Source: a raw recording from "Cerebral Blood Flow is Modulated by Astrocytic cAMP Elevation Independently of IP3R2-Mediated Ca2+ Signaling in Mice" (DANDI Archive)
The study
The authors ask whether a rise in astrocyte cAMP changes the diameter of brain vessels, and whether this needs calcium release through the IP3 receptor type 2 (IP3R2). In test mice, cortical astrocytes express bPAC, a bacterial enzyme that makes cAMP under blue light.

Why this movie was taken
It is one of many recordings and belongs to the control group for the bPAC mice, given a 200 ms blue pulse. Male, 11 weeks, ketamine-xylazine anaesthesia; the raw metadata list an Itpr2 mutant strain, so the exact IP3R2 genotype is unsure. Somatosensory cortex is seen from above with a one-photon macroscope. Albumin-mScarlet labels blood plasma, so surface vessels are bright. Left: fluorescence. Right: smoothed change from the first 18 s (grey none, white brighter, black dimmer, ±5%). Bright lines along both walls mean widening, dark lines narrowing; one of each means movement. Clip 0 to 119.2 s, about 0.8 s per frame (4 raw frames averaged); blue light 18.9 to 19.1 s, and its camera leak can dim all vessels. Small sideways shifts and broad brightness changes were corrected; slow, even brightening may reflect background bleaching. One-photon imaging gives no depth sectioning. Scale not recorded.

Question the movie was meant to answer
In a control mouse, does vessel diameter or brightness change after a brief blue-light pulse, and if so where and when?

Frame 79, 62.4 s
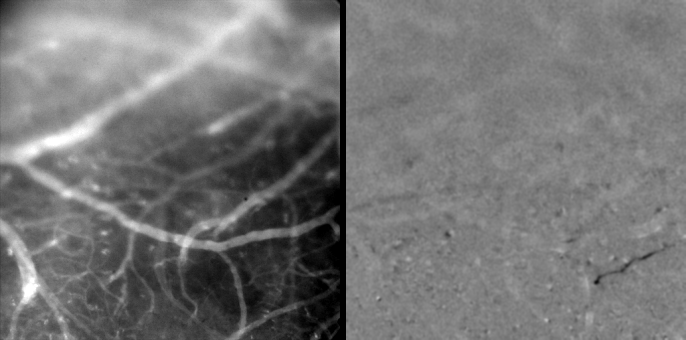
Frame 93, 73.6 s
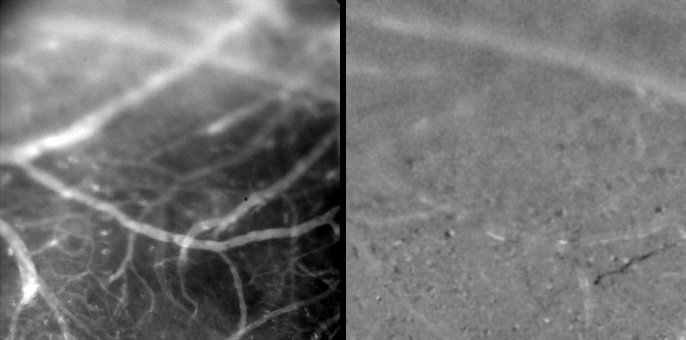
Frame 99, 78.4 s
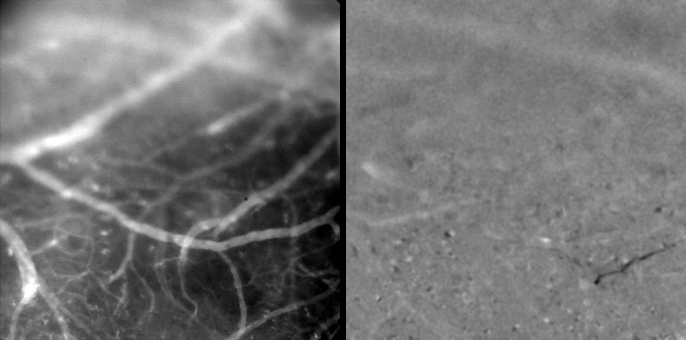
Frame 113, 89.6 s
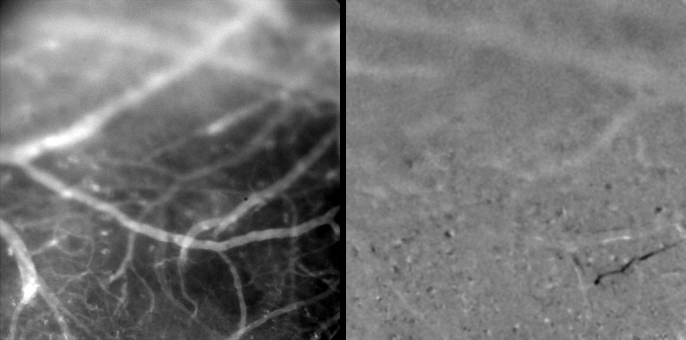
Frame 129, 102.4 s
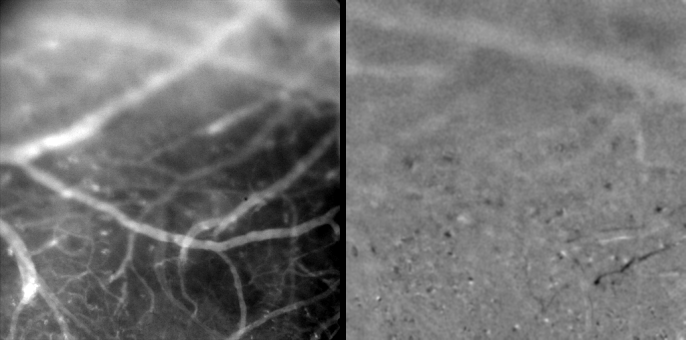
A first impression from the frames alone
A single thin vessel switches within one frame to a low plasma signal and stays there. Seen: the vessel becomes sharply dark along its whole visible length at 60.8 s and stays dark to 119.2 s, while its neighbours do not share the loss. The notes give about half the signal lost within 0.8 s, and report the vessel equally dim in another recording of this mouse. Known: red cells exclude labelled albumin, so plasma signal falls when the red-cell fraction rises or the lumen narrows. Inference: the vessel has two flow states. The unusual one may be the earlier plasma-rich, cell-poor state, so the event could be red cells re-entering (recruitment) rather than a blockage. A near-simultaneous change along the length fits rapid filling better than a slow constriction. It is the largest and cleanest event in the movie and comes about 42 s after the light.

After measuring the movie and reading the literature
A stalled small brain vessel suddenly flows again
In one anaesthetised control mouse, a thin surface brain vessel that held almost motionless plasma, with a few creeping bands thought to be red cells at its far end, for at least the first 58 seconds suddenly began to flow again and refilled, most likely with red cells, within about two seconds.

Small brain vessels sometimes stop: cells lodge, flow halts, and some seconds later it resumes. This movie appears to catch one such resumption, in one vessel of one control mouse. Cells were not labelled, so red cells and any plug are inferred.

The first reader saw a thin vessel turn dark at 60.8 s. That is real. Its signal over background halves (306 to 155 raw units), a jump about twenty times earlier frame noise; focus, registration and nine neighbouring stretches do not share it. Its fitted width hardly changes, though so thin a vessel is near the resolution limit. Red cells exclude the albumin label, so a dim lumen most likely holds more red cells.

Two measurements tell what the earlier state was. First, passing red cells make the signal flicker. Before the event the vessel hardly flickers (SD 3.9); afterwards it does (14.4), as in the other recording of this mouse (10.7-11.1). The rise is present in 6 of 6 stretches. The low state is therefore the ordinary flowing one, as the first reader guessed. Second, the bright state was not brisk plasma flow. At the far end, light and dark bands creep toward the fork at 0.20 pixels per second from the first frame to 57.6 s. They are absent on six parallel lines beside the vessel, absent after the event, and absent in the other recording; the field did not drift. This is an almost stalled column, mostly of plasma.

The restart has two steps. From 58.4 s the bands vanish and the far end brightens, as if flushed by plasma. By 60.8 s the rest has darkened, more advanced near the bulb (Spearman -0.78), which suggests flow from bulb to arm. Frames averaged to 0.8 s are too slow for a front speed.

The best explanation is spontaneous release of a stall lasting at least 58 s; its start lies before the clip. An obstruction near the bulb that held red cells back is plausible but untested, as is the cause of release. The stall predates the blue light, and nearby larger vessels do not widen at release. None of five other movies shows the switch, and only one of them contains this vessel. A branch left of the bulb, which I first counted in, barely changed.

Stalls and their release are well described in mouse cortex. Nearest is PMC10495839, where most last under 8 s; a review cites a mean near 15 s, up to a minute (PMC13334891). What is left as new is the creeping plasma column and two-step refill, seen with a simple macroscope. The source paper could not be read; its record does not mention this.

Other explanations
Onset of a blockage or constriction at 60.8 s (about 4%): for it, the vessel is only about 2-3 px wide, near the resolution limit, so an unchanged fitted width cannot fully exclude narrowing. Against it, flicker rises in 6 of 6 stretches and the creeping pattern is before, not after.
Brisk cell-free plasma flow (skimming) before the event (about 6%): predicts a quiet bright lumen but not bands creeping at 0.2 px/s on the same line. It survives only if the far-end bands belong to another overlapping vessel or to a side limb; their clearance 2-3 frames before the refill argues against that.
Wall movement or drift making the bands (about 2%): field shift <=0.04 px over the movie, no such bands 4-8 px aside, arm and fork widths constant (8.87±0.04 and 5.85±0.07 px).
Focus, registration, splice or contrast artefact (<1%): checks.
Release by local dilation: no width change in arm, fork limb or descending branch at frames 73-77; upstream or deep dilation untested.

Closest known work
PMC10495839 (opened, passages) is nearest: Bessel two-photon imaging of mouse cortex; spontaneous stalls seen as fixed red-cell shadows, then normal flow resumes; most last <8 s; fewer around dilations. Same phenomenon. Left as new here: a one-photon macroscope, a largely plasma-filled segment held >=58 s, visible creep, and a two-step refill. By its strict rule any movement counts as flowing.
PMC13334891 (review, opened, passages): up to 3% of capillaries stalled at a moment; cites Erdener 2019, about 0.45% stalled, mean about 15 s, up to a minute, more with acute windows and isoflurane. Same kind.
PMC12340613 (opened, passages): red-cell flux falls to zero in stalls and oxygen recovers on resumption; no plasma-column refill in passages read.
PMC8962364 (opened, passages): OCT stalls after pericyte loss, tied to leukocyte adhesion; no release dynamics in passages read.
PMC8754422 (opened, passages): review of stalls in dementia models.
PMC11045747 (listing only, not opened): wide-field tracking of labelled red cells.

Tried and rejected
Against or not supporting my reading: the leftward continuation beyond the bulb, which I first read from the flicker map as switching too, is withdrawn: flicker rises only 7.0 to 9.2 and it brightens by 17-29 raw units. The leftmost diagonal does not change (5.4 to 6.2). The bulb flickered before the event. Bulb-to-arm order has exceptions, and sub-frame fractions are noisy (post-event SD 0.12-0.20), so no front speed is claimed. Background-subtracted fractions at the far right were unusable.
Bleaching as a test of stagnation: only about 2.4% of the contrast per minute lost, not decisive.
Averaging: 4 raw frames per frame blurs timing to 0.8 s and lowers flicker; it cannot create a lasting step or path-bound bands. The clip is an excerpt, so the stall's start is unseen and 58 s is a minimum. Broad brightness division acts on large scales, not on one thin line. One-photon projection could overlay another vessel at the far end. About 15% of a box at the far end is clipped to black, but no centre-line point there is (minimum 11.5 grey).
Speed in micrometres: no scale. Order of the two same-mouse recordings: unknown.
Step detector hits elsewhere were judged as moving or pulsing larger vessels from position only; the sliding-flicker detector found the main vessel as positive control.

